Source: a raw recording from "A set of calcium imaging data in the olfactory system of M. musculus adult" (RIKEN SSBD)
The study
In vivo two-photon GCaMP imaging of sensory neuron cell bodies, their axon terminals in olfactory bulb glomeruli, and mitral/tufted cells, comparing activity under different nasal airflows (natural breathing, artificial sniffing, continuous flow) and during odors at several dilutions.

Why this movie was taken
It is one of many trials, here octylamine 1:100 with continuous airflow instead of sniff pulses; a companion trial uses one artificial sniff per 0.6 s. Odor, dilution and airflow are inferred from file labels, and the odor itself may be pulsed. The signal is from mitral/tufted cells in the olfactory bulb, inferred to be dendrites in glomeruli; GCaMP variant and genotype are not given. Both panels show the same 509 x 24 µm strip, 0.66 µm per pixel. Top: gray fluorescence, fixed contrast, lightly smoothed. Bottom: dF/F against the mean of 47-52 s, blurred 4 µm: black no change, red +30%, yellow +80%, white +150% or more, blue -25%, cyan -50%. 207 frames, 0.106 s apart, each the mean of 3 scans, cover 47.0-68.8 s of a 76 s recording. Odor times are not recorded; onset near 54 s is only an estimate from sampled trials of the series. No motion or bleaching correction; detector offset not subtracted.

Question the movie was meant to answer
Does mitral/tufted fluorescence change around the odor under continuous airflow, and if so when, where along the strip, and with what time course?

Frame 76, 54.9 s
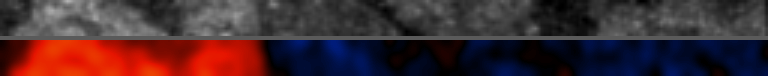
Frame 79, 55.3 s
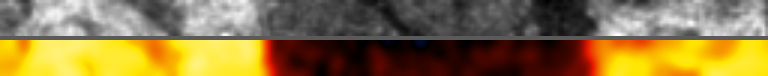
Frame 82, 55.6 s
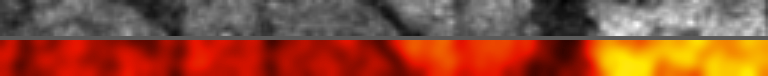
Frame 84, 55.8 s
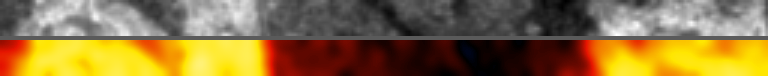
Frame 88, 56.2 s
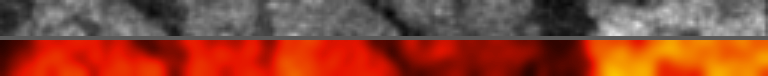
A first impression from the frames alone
A fixed-order 0.6 s burst rhythm runs under continuous airflow, but only while the odor response lasts. Seen: output-neuron dendrites burst about every 0.6 s from 54.9 s to about 61 s in a constant order. The first two glomeruli lead, the dendrites beyond the widest gap follow about 0.1 s later, and those beside the gap about 0.25 s later. No such rhythm is seen before or after. Known: sniffing normally imposes this kind of rhythm, and continuous flow should remove it. Inference: octylamine may arrive in pulses or with leftover periodic pressure. Otherwise the bulb, or tracheal breathing coupled to it, supplies a rhythm that odor input unmasks. Either way, glomeruli turn one drive into distinct phases without a sniff cycle.

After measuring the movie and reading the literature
Pulsed odor drives ordered bursts without sniffing
With air flowing steadily through the nose, smell-processing units in a mouse's olfactory bulb still fired ten clock-like bursts in a fixed order during the odor, most likely because the odor itself arrived as ten puffs 0.6 s apart.

The test that would settle the cause, a record of valves, odor or breathing, is not available. The rhythm and its order are seen; what drives them is inferred.

In the olfactory bulb, glomeruli are the units where sensory axons meet dendrites of output (mitral/tufted) cells. Normally each sniff imposes a rhythm on them. Here sniffs were replaced by steady nasal airflow, yet the dendrites burst rhythmically during the odor.

The observation is right. Between about 55 and 61 s, three groups of dendrites burst ten times at 0.600-0.603 s, with 5-12 ms scatter. The first two glomeruli lead, those beyond the widest gap follow by 0.12 s, and those beside it by 0.25 s, in 10 of 10 bursts here and 10 of 10 in the replicate. The rhythm occupies 210 of 256 image columns during odor and none before or after. Motion is about half a pixel or less, and averaging three scans per frame blurs peaks without creating a 0.6 s period. The two trials look like one field in one animal.

Some measurements narrow the claim. The third region responds to odor but ramps up without the rhythm, 0 of 33 columns. First-cycle gaps are longer. Lags tend to shrink a few milliseconds per cycle, so the order is fixed but the lags are only nearly constant. The late group dips below baseline while the leaders first fire, which suggests inhibition but does not prove it.

The bolder interpretation, a rhythm from the bulb or from tracheal breathing, is poorly supported. The period matches the rig's 0.6 s clock, there are ten bursts in both trials, burst times move with odor onset (to within about 0.03 s), and the rhythm ends with the odor. The record warns that the odor may be pulsed. Pulsed odor in steady air is the best explanation (about 92%). Valve pressure alone is unlikely: airflow pulses without odor make these groups peak within about 0.04 s of each other.

What remains is that one shared periodic drive becomes distinct glomerular phases without a sniff cycle. That is ordinary: mitral/tufted cells follow odor pulses at constant external flow (PMC9145232), steady flow produces no slow bulb rhythm (PMC3027679), and latencies are glomerulus-specific (PMC8059884, PMC6397951). The likely source, Iwata et al. 2017 (cited), could not be opened; the label Fig8-S8 suggests it plots this comparison. Lags were larger under steady than periodic flow (D 0.12-0.13 versus 0.06 s, C 0.25-0.28 versus 0.15 s), two trials each, probably the paper's own subject. I score it low.

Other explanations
1. Odor-unmasked internal rhythm of the bulb (about 1-2%). Against: period equals the rig clock in 2 of 2 trials, low jitter, immediate stop, ten bursts in both. An internal rhythm reset at odor onset would also be onset-locked, so locking alone does not exclude it.

2. Tracheal breathing coupled to the bulb (about 2%). Against: same clock argument; respiration was 2.8 Hz in anaesthetised mice in one study (PMC9145232), not 1.67 Hz; peaks move with odor onset. No breathing trace exists to test it directly.

3. Valve pressure pulses sensed mechanically without odor pulsing (about 3%). Against: airflow pulses without odor, in the periodic trials, give A, C and D peaks within about 0.04 s, whereas here the spread is about 0.25 s. A pressure contribution added to odor puffs is not excluded.

4. Motion, averaging or display artefact (<1%). Against: region-specific phases, small shifts, silent baseline, replication. Each frame averages 3 scans (0.106 s), which blurs peaks and limits single-peak timing but does not create a 0.6 s period.

5. Indicator kinetics or saturation instead of firing time: can shift lags by tens of ms; onset gaps of 0.27 and 0.40 s are too large for this alone (inference).

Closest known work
Nearest opened: PMC9145232 (passages). Anaesthetised mouse mitral/tufted cells encode odor-pulse frequencies up to 20 Hz with total air flow held constant by an anti-correlated odorless valve. Same: pulsed odor drives a rhythm at constant external flow. Differs: animals breathed freely, electrophysiology, no comparison of glomerular order. Left as new: little, a two-trial example of order across glomeruli at steady nasal flow, probably already in the source paper.

Iwata et al. 2017 (no PMC id, not opened; from citations in checks and memory): probably the source.

PMC3027679 (opened, passages): tracheotomised rats; continuous odorless nasal airflow gives no slow bulb rhythm. Same: quiet baseline. Differs: LFP/units, no odor puffs.

PMC8059884 (opened, passages): glutamate input to mitral/tufted dendrites has glomerulus-specific latencies consistent over inhalations. Differs: inhalation-driven.

PMC6397951 (opened, passages): glomerulus-specific onset latencies over about 150 ms. Differs: juxtaglomerular cells, breathing.

PMC6597857 (opened, passages): diverse mitral/tufted latencies under artificial inhalation.

PMC7378796 (opened, passages): sniff-locking visible in GCaMP6f, delayed 75-100 ms from spikes.

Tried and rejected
- Motion, saturation, duplicated frames: rejected.
- Hidden 0.6 s rhythm outside the odor under steady flow: 0 of 256 columns before and after, in both trials; the region fit finds it in periodic trials.
- Same phase in all groups: rejected.
- Free-running drift: phase moves <=0.016 s between halves in A, C, D; small lag shrinkage remains.
- Third region as part of the burst order: rejected, 0 of 33 columns, though strongly rhythmic during odor in periodic trials (0.78-0.86).
- Stimulus or breathing trace: none available.
- Open-access copy of the likely source: not found.

